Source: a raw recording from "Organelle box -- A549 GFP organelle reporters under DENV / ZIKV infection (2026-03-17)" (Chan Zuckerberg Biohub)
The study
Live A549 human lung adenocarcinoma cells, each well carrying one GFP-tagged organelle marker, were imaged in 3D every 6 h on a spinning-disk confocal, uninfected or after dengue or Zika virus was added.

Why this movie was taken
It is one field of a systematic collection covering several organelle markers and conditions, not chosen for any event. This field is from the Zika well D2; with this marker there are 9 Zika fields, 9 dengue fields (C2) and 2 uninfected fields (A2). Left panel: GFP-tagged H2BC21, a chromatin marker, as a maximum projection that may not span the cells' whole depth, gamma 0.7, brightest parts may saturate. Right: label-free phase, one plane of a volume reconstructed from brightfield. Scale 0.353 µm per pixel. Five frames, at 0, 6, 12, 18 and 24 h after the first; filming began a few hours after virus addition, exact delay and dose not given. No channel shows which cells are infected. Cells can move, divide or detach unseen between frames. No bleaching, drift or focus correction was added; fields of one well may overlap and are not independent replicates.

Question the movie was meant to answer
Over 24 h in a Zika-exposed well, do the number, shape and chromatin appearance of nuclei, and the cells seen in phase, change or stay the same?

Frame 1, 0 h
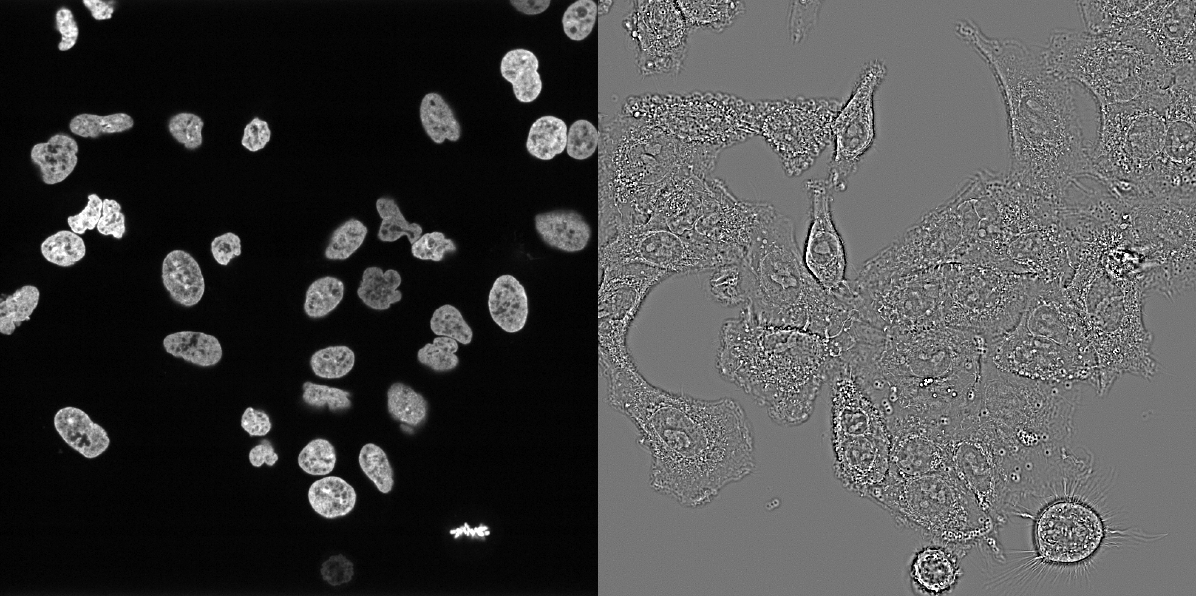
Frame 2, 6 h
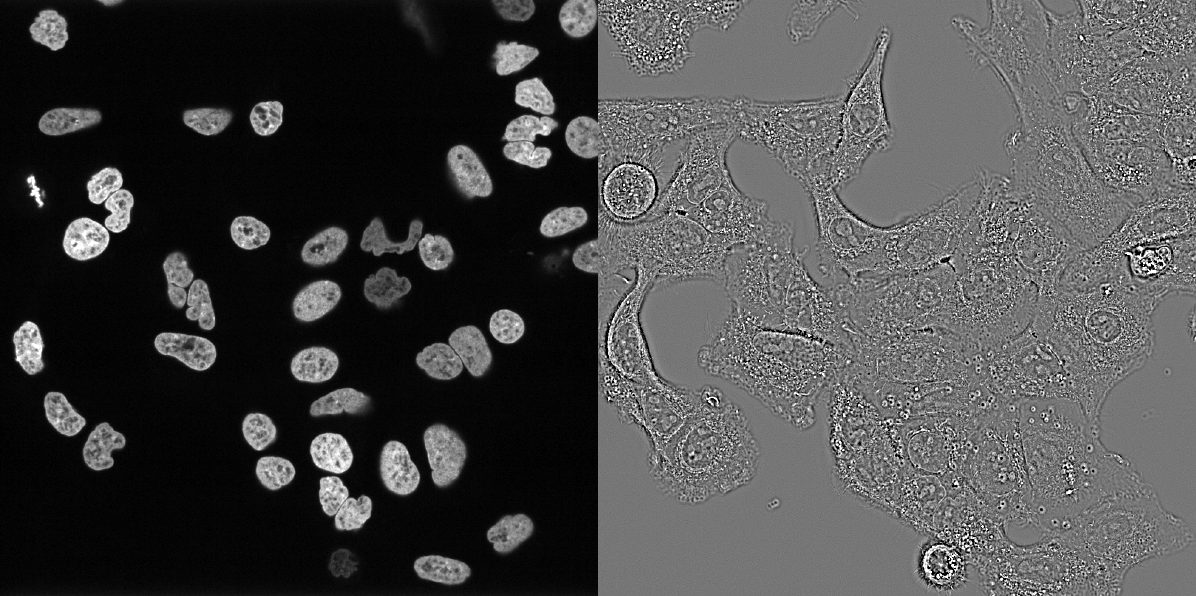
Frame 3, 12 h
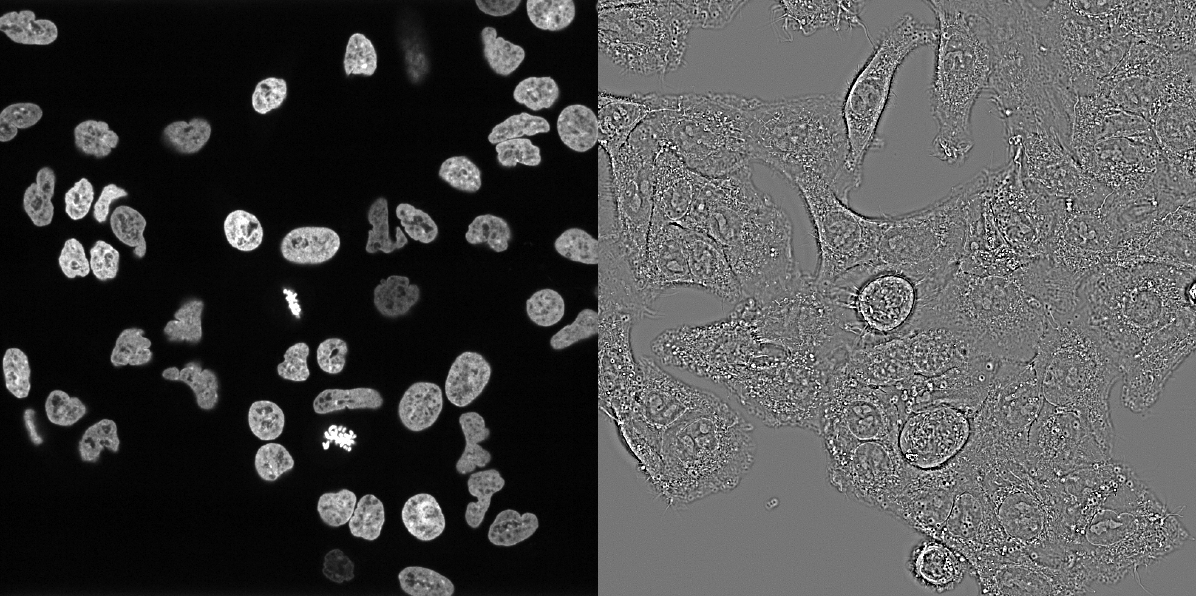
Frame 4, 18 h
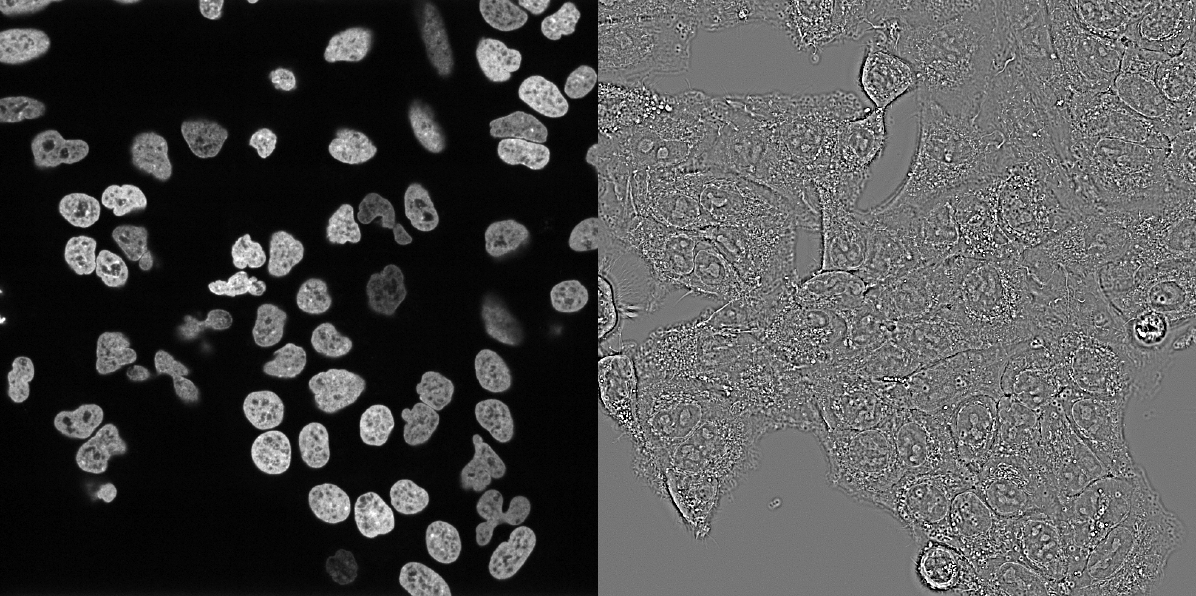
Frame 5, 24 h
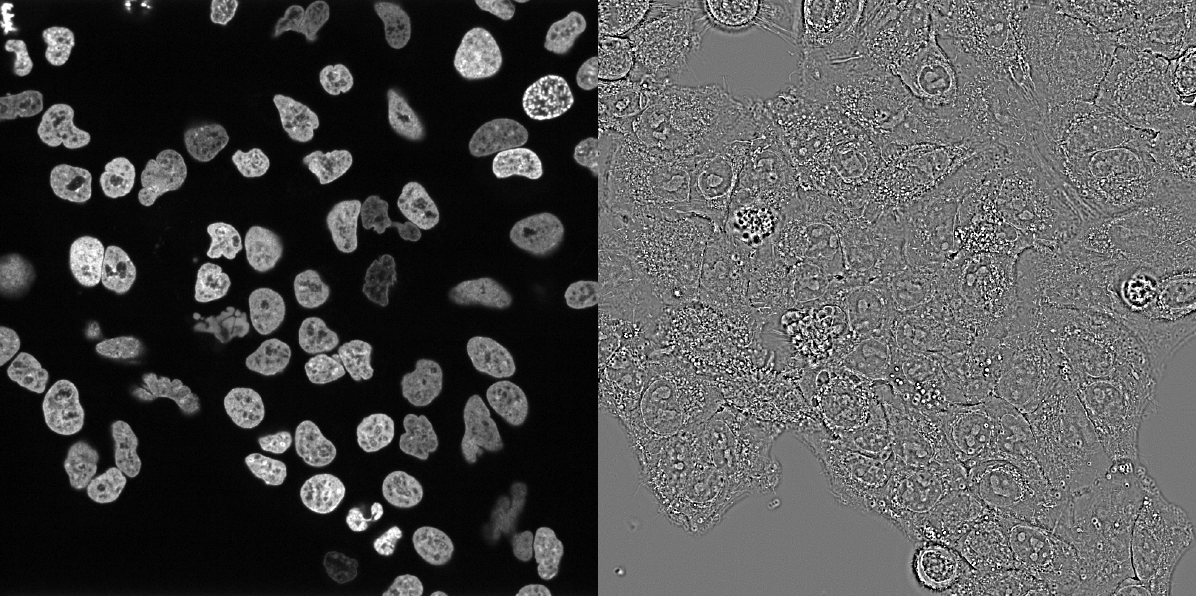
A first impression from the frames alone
One nucleus progressively loses H2B signal and goes from rosette to smooth to crinkled without dividing or condensing. Seen: a dim, multilobed nucleus stays near the same place in all five frames. It is rosette-lobed at 0 h, more rounded with large dark holes by 12-18 h, and shrunken, crinkled and fainter at 24 h. Earlier measurement gave about 60% loss of summed signal, with an area fall from about 200 to 160 µm² in the last step, while the typical nucleus kept its brightness. Known: apoptosis usually compacts chromatin into bright masses, so dimming with shrinkage is not the classic picture. Inference: slow histone loss, reduced synthesis of tagged histone (for example under viral translational shutdown), nuclear leakage, or rising out of the projected depth. The gradual course over 24 h suggests a slow process before death.

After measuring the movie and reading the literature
A dim nucleus fades and wrinkles without dividing
One already-dim cell nucleus in a Zika-exposed dish lost about 60% of its projected tagged-histone signal in a day and ended shrunken and wrinkled, but dim nuclei without virus also fade, and some also shrink, so nothing ties this to infection.

What was not tested comes first. Total histone over the full depth, DNA content and infection of this cell cannot be read from these movies, so the cause is untested. The comparison that could be made, with uninfected wells, went against a Zika-specific reading.

The observation itself holds for one nucleus in one field, in 5 of 5 frames. Its projected H2B signal falls 80, 57, 53, 44, 31 thousand units, and its area is 200, 182, 192, 195, 161 µm². A wider aperture gives the same 61% fall. A stationary rounded cell in the same field stays at 13.5 to 15.7 thousand, and the field median is flat, so bleaching and lamp drift are ruled out. Its edge remains sharp. A maximum projection shows peak concentration, however, and could still exaggerate the fall or contribute to the rim.

From 0 to 18 h it is mainly fading of a nucleus that was already the dimmest well-formed one. From 18 to 24 h it shrinks, wrinkles and keeps its signal at the rim, with the highest rim-to-interior ratio, 1.84, of 286 nuclei in six fields at 24 h. Phase shows granules gathered round it. Stress or slow degeneration is an inference, because filming ends there.

The fading is ordinary for dim nuclei here. In-focus dim nuclei at 24 h are 8 of 84 in two uninfected fields, 9 of 140 in three Zika fields and 1 of 48 in a dengue field. All five dim uninfected nuclei followed by hand without division faded, over 12 to 24 h. One fell to 0.60 of its start by 18 h, against 0.54 here, though it lost some focus. Two uninfected sisters also shrank to 114 µm² in the last 6 h with a rising rim ratio, a weaker version of the same end. Against the view that dim nuclei always fade, one dim Zika-well nucleus rose from 43 to 55 thousand, and the nucleus reported here faded most of the six followed from 0 to 24 h. These comparison nuclei were hand-picked for dimness, so they show that fading occurs without virus, not how often.

The favoured explanation, at about even odds, is loss or replacement of tagged histone in a cell making little reporter, with late shrinkage. The usual stability of H2B counts against it. Zika slows protein synthesis in A549 cells by 34% at 24 h, but that would not remove an existing stable pool, and dengue raised histone levels in liver cells. Histone loss is known in senescence. No paper accompanies the record. What is left as new is one cell's time course of uncertain cause.

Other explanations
1. Zika-driven loss of histone supply (translation shutdown, capsid-histone binding), about 0.1. For: Zika well; A549 protein synthesis falls 34% at 24 h and 64% at 48 h after infection; sharp, dim, irregular, rim-bright objects at 24 h are 2 of 9 sharp dim nuclei in Zika fields and 0 of 8 in uninfected. Against: those two are neighbours in one field and one is a lobe of the hooked nucleus, so this is not a usable difference; infection status unknown; dimming equally common without virus; stopping synthesis cannot by itself remove a stable pool; dengue raised histone levels in liver cells. 
2. Slow non-apoptotic death or nuclear leakage, about 0.2. For: shrinkage, wrinkling, rim signal, clustered granules at 24 h. Against: dimming began by 6 h in a flat attached cell; halo is only 0.3-0.6 grey units and steady after 6 h; no death is filmed; milder shrinkage also occurs without virus. 
3. Geometry or depth in the maximum projection, about 0.17. A maximum projection reports peak concentration, and may not span the nucleus, so it could produce part of the fall, and shape change could contribute to the rim. Against it explaining everything: edges stay sharp, and constant content would need about 2.6 times more thickness (inference). 
4. Bleaching, lamp or display scaling, below 0.03: controls flat. 
5. Mistaken identity between 6 h frames, below 0.03: position, outline and dimness continuous.

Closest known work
Nearest opened: PMC8265652 (opened), Zika in A549 lowers protein synthesis 34, 64, 68% at 24, 48, 72 h; same virus and cell line, bulk blots, no histone or nuclear imaging. PMC10886805 (opened), review of histone loss in ageing and senescence, including chromatin fragments digested in lysosomes; same kind of loss, slower, no virus. PMC3164731 (opened), dengue capsid binds core histones and infection raises histone amounts in liver cells; opposite direction. PMC13288479 (opened), Zika and West Nile replication sites gather on one side of the nucleus in A549; may relate to the perinuclear granules, no chromatin result in the passages read. PMC2408727 (opened), H2B-GFP reporter expression varies between cells independently of intended control; other system. PMC6123973 (opened), H2B-GFP imaging with a separate DNA dye; the needed check. PMC9555206 (abstract only), Zika causes vacuoles of paraptosis, necrosis and apoptosis in neural progenitors. What is left as new is one cell's time course, with cause unknown.

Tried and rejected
Automatic linking gave 47 five-frame tracks (16, 7, 7, 8, 9 per field; none in UN4), many crossing divisions or merged nuclei, so low ratios such as UN6 0.32, which spans a division, were not counted. UN6 frame 2 is globally dim and UN4 at 6 and 12 h is black, so they were left out. The hooked neighbour could not be segmented reliably (sums 57 to 191 thousand) and its fading is not claimed. The ZIKV4 nucleus going 135 to 95 thousand is partly out of focus and not counted. First counts of dim nuclei mixed in blurred ones, notably in ZIKV4 (5 dim, 1 sharp), so the final counts use sharp nuclei only. The UN4 nucleus was sharper at 0 h (0.41) than at 18 and 24 h (0.28, 0.33), so some of its fall may be focus. The two ZIKV1 dim nuclei may be swapped in late frames; their total goes 131 to 112 thousand. A last search on histone turnover was refused by the limit, so that argument rests on general knowledge.

